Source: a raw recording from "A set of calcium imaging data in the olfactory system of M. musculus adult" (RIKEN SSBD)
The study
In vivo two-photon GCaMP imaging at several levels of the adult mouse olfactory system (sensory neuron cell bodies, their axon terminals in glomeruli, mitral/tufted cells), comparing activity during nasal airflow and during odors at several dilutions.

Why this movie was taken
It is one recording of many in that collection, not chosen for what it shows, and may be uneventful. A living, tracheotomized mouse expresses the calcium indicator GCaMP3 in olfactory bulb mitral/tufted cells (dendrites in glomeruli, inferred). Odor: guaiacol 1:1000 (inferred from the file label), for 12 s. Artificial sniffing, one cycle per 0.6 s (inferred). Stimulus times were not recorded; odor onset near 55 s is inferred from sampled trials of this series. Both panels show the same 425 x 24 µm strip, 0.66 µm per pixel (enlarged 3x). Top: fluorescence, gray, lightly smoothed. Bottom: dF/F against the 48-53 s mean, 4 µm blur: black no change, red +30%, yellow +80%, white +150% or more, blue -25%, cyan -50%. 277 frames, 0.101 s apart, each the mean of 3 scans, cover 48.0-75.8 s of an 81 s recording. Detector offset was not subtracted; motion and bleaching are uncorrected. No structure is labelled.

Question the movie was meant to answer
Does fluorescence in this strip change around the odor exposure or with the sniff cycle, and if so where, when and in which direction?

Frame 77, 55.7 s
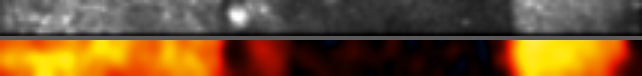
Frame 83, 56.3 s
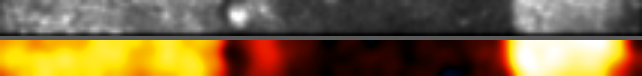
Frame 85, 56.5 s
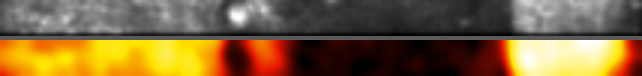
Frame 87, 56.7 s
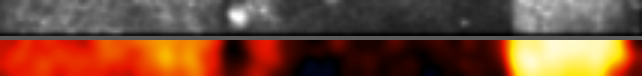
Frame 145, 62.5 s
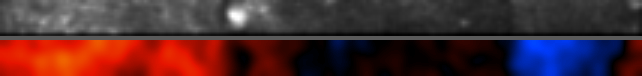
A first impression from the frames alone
The most strongly excited glomerulus collapses below baseline during odor, then its sniff responses regrow past their pre-odor size. Seen: mitral/tufted GCaMP3 rises to nearly +140% by 56.1 s with the sniff rhythm merged into a plateau. It crosses its mean near 58.8 s and stays 15-20% below it with almost no rhythm until about 70.5 s. From 72.5 s its sniff peaks grow from about +1% through +13, +28, +39 and +49 to +57%. The increments (12, 15, 11, 10, 8 points) shrink over the last sniffs, which suggests a saturating approach rather than open-ended growth. Both the excess and the deficit stop at the same edge, and adjacent neuropil is flat, so bleaching, whole-field motion or blood absorption fit poorly. The background says the same sequence recurs in three other guaiacol trials. Established: strong odor can adapt sensory neurons or drive them into depolarization block, and inhibition can act on their terminals or on the tuft. Inference: a high-affinity glomerulus crosses from tonic drive into block or adaptation and passes back through its sensitive range as odor falls, so its activity late in a long exposure reports strong odor as if it were absent.

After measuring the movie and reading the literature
Strong odor quiets its best-responding glomerulus for seconds
In four repeat recordings from apparently one mouse, the olfactory-bulb spot that responded most strongly to a smoky odor went nearly quiet after three to five seconds, barely following the artificial sniffs while neighboring spots still did, and then returned a few seconds after the odor had apparently been turned off.

First, what could not be tested: no axon-terminal recording, lower dilution, blank or drug trial was available, so the cause of the silence is inferred.

At odor onset the right-hand glomerulus is the most strongly driven structure in the strip. It reaches +139%, its sniff rhythm merges into a plateau, and it passes below its mean 3.2 s later. Until about 70 s it sits near -18% with its sniff-locked signal reduced about tenfold (8.9 to 0.85 points), then regrows to sniff peaks of +58%. The first reader described this correctly. Collapse and regrowth occur in 4 of 4 trials, the clear dip below baseline in 3 of 4. All four share one field and apparently one animal, so this is repeatability of one glomerulus, not generality.

The dip looks like removal of ongoing activity down to a resting level. Relative to adjacent neuropil the suppressed brightness is nearly constant (1.24-1.28) although pre-odor brightness varies (1.41-1.81). Trial 10, with little pre-odor activity, shows almost no dip (-3.4%) and does not fall below its own trough. Pixels with the largest airflow response lose most (r 0.90-0.98, and 0.78-0.94 after allowing for odor peak), though indicator density contributes. Silence is not complete: a residual rhythm of about one point remains.

Airflow did not fail. The middle patch keeps most of its airflow rhythm, although it weakens late in trials 8 and 10, and the left glomerulus follows every sniff. Drift is about one pixel. Averaging three scans cannot create a change lasting ten seconds.

Why the response regrows is less certain. The left glomerulus, with little or no pre-odor rhythm, still responds 7-8 s after the inferred offset, so residual guaiacol is plausible. I first read the regrown peaks as earlier in the sniff than the airflow peaks, but the shift vanishes within the uncertainty of the sniff frequency. Rebound of the airflow response therefore stays open.

The first reader's explanation is partly supported. Loss of input fits better than depolarization block of the tuft, because calcium falls to a floor. Sensory-neuron adaptation or spike failure cannot be separated from presynaptic or lateral inhibition. The suggestion that activity "reports strong odor as absent" applies to this glomerulus only; the left one keeps signaling.

The biology is known in kind. The nearest paper opened, PMC8059884, reports highly adapting glutamate input at high concentration and mitral/tufted suppression with reduced glutamate; PMC11908152 reports glomeruli responding less to stronger odor. What remains is one glomerulus nearly losing its airflow signal while a neighbor largely keeps its own, then returning. The probable source paper was unreadable and may plot it. Terminal imaging at several dilutions would decide.

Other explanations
1. Inhibition of terminals or tuft, local (GABA-B/D2) or lateral. For: the left glomerulus stays active throughout; the middle patch also weakens in trials 8 and 10. Against: near-total loss in one glomerulus while the middle patch mostly keeps its rhythm; suppression outlasts the left glomerulus's step down by 2-3 s. About 35%, overlapping with the best explanation (presynaptic inhibition is also input loss).
2. Depolarization block of mitral/tufted cells. For: a merged plateau precedes collapse. Against: calcium falls below the between-sniff trough in 3 of 4 trials. About 10%.
3. Regrowth as rebound or enlarged airflow response after release from inhibition or adaptation. For: timing cannot separate it from odor-driven regrowth. Against: the left glomerulus, without a pre-odor airflow response, also grows late. About 30%.
4. Motion, bleaching, blood absorption, display artefact. Against: sharp glomerular edge, flat neuropil, about 1 px drift, recovery, 4 of 4 trials. Under 3%. The size of the dF/F dip does depend on the 48-53 s reference.
5. Lost airflow. Excluded by concurrent rhythms in two patches.

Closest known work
PMC8059884 (opened; nearest): glutamate input to mouse mitral/tufted dendrites changes in many glomeruli from steady inhalation-linked transients at low concentration to highly adapting responses at higher ones; suppressive mitral/tufted calcium responses usually accompany glutamate below baseline, attributed to sensory adaptation, receptor-level inhibition or loss of ongoing drive. Same: strong adaptation, suppression as lost drive. Left as new, in the passages read: one glomerulus losing its airflow rhythm to a nearly constant floor while a neighbor largely keeps its own, then regrowing after the inferred offset (4 of 4 trials, one field).
PMC11908152 (opened): nearly half of mitral/tufted glomeruli respond less at higher concentration, more so when sensitive; attributed to bulb inhibition, stated not to be rapid adaptation. Differs: across concentrations, not within one exposure.
PMC4585128 (opened): 30 s odor habituates glomeruli through reduced peripheral input; tested with later 1 s pulses, recovery in minutes.
PMC5951802 (opened): gradual average decline during continuous odor.
PMC8474650 (opened; passages gave aims and methods): bulb contribution to adaptation with repeated 3 s odors.
PMC13116878 (opened): resting glomerular calcium depends partly on airflow and sensory-neuron firing; consistent with a floor set by lost input.
PMC6175855 (opened; no match to search words).
PMC6666444 (Lecoq 2009, 'Peripheral adaptation codes for high odor concentration in glomeruli'): not in the collection; title very close.

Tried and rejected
Rejected as causes: motion, color-map clipping (only trial 10's peak nears the limit), duplicated frames, field-wide dimming, lost airflow.
Withdrawn by me: 'regrown responses have odor-like earlier timing' (depends on assumed sniff clock) and 'falls to the brightness of adjacent silent neuropil' (true only of a distant patch).
Rejected: a fixed percentage dip, because trial 10 shows -3.4%.
Projection, averaging, excerpting: each frame averages 3 scans (0.1 s), six frames per sniff, too short to create a collapse of about 10 s; the 4 µm blur softens edges and may leak some rhythm. The unsubtracted offset alters percentages, not the sequence. The excerpt ends at 75.8 s, so the final plateau of the regrowth is not seen.
Not pursued: the middle patch's late decline (about -12 to -20%). Searches for sensory-neuron depolarization block in mouse gave no direct match.

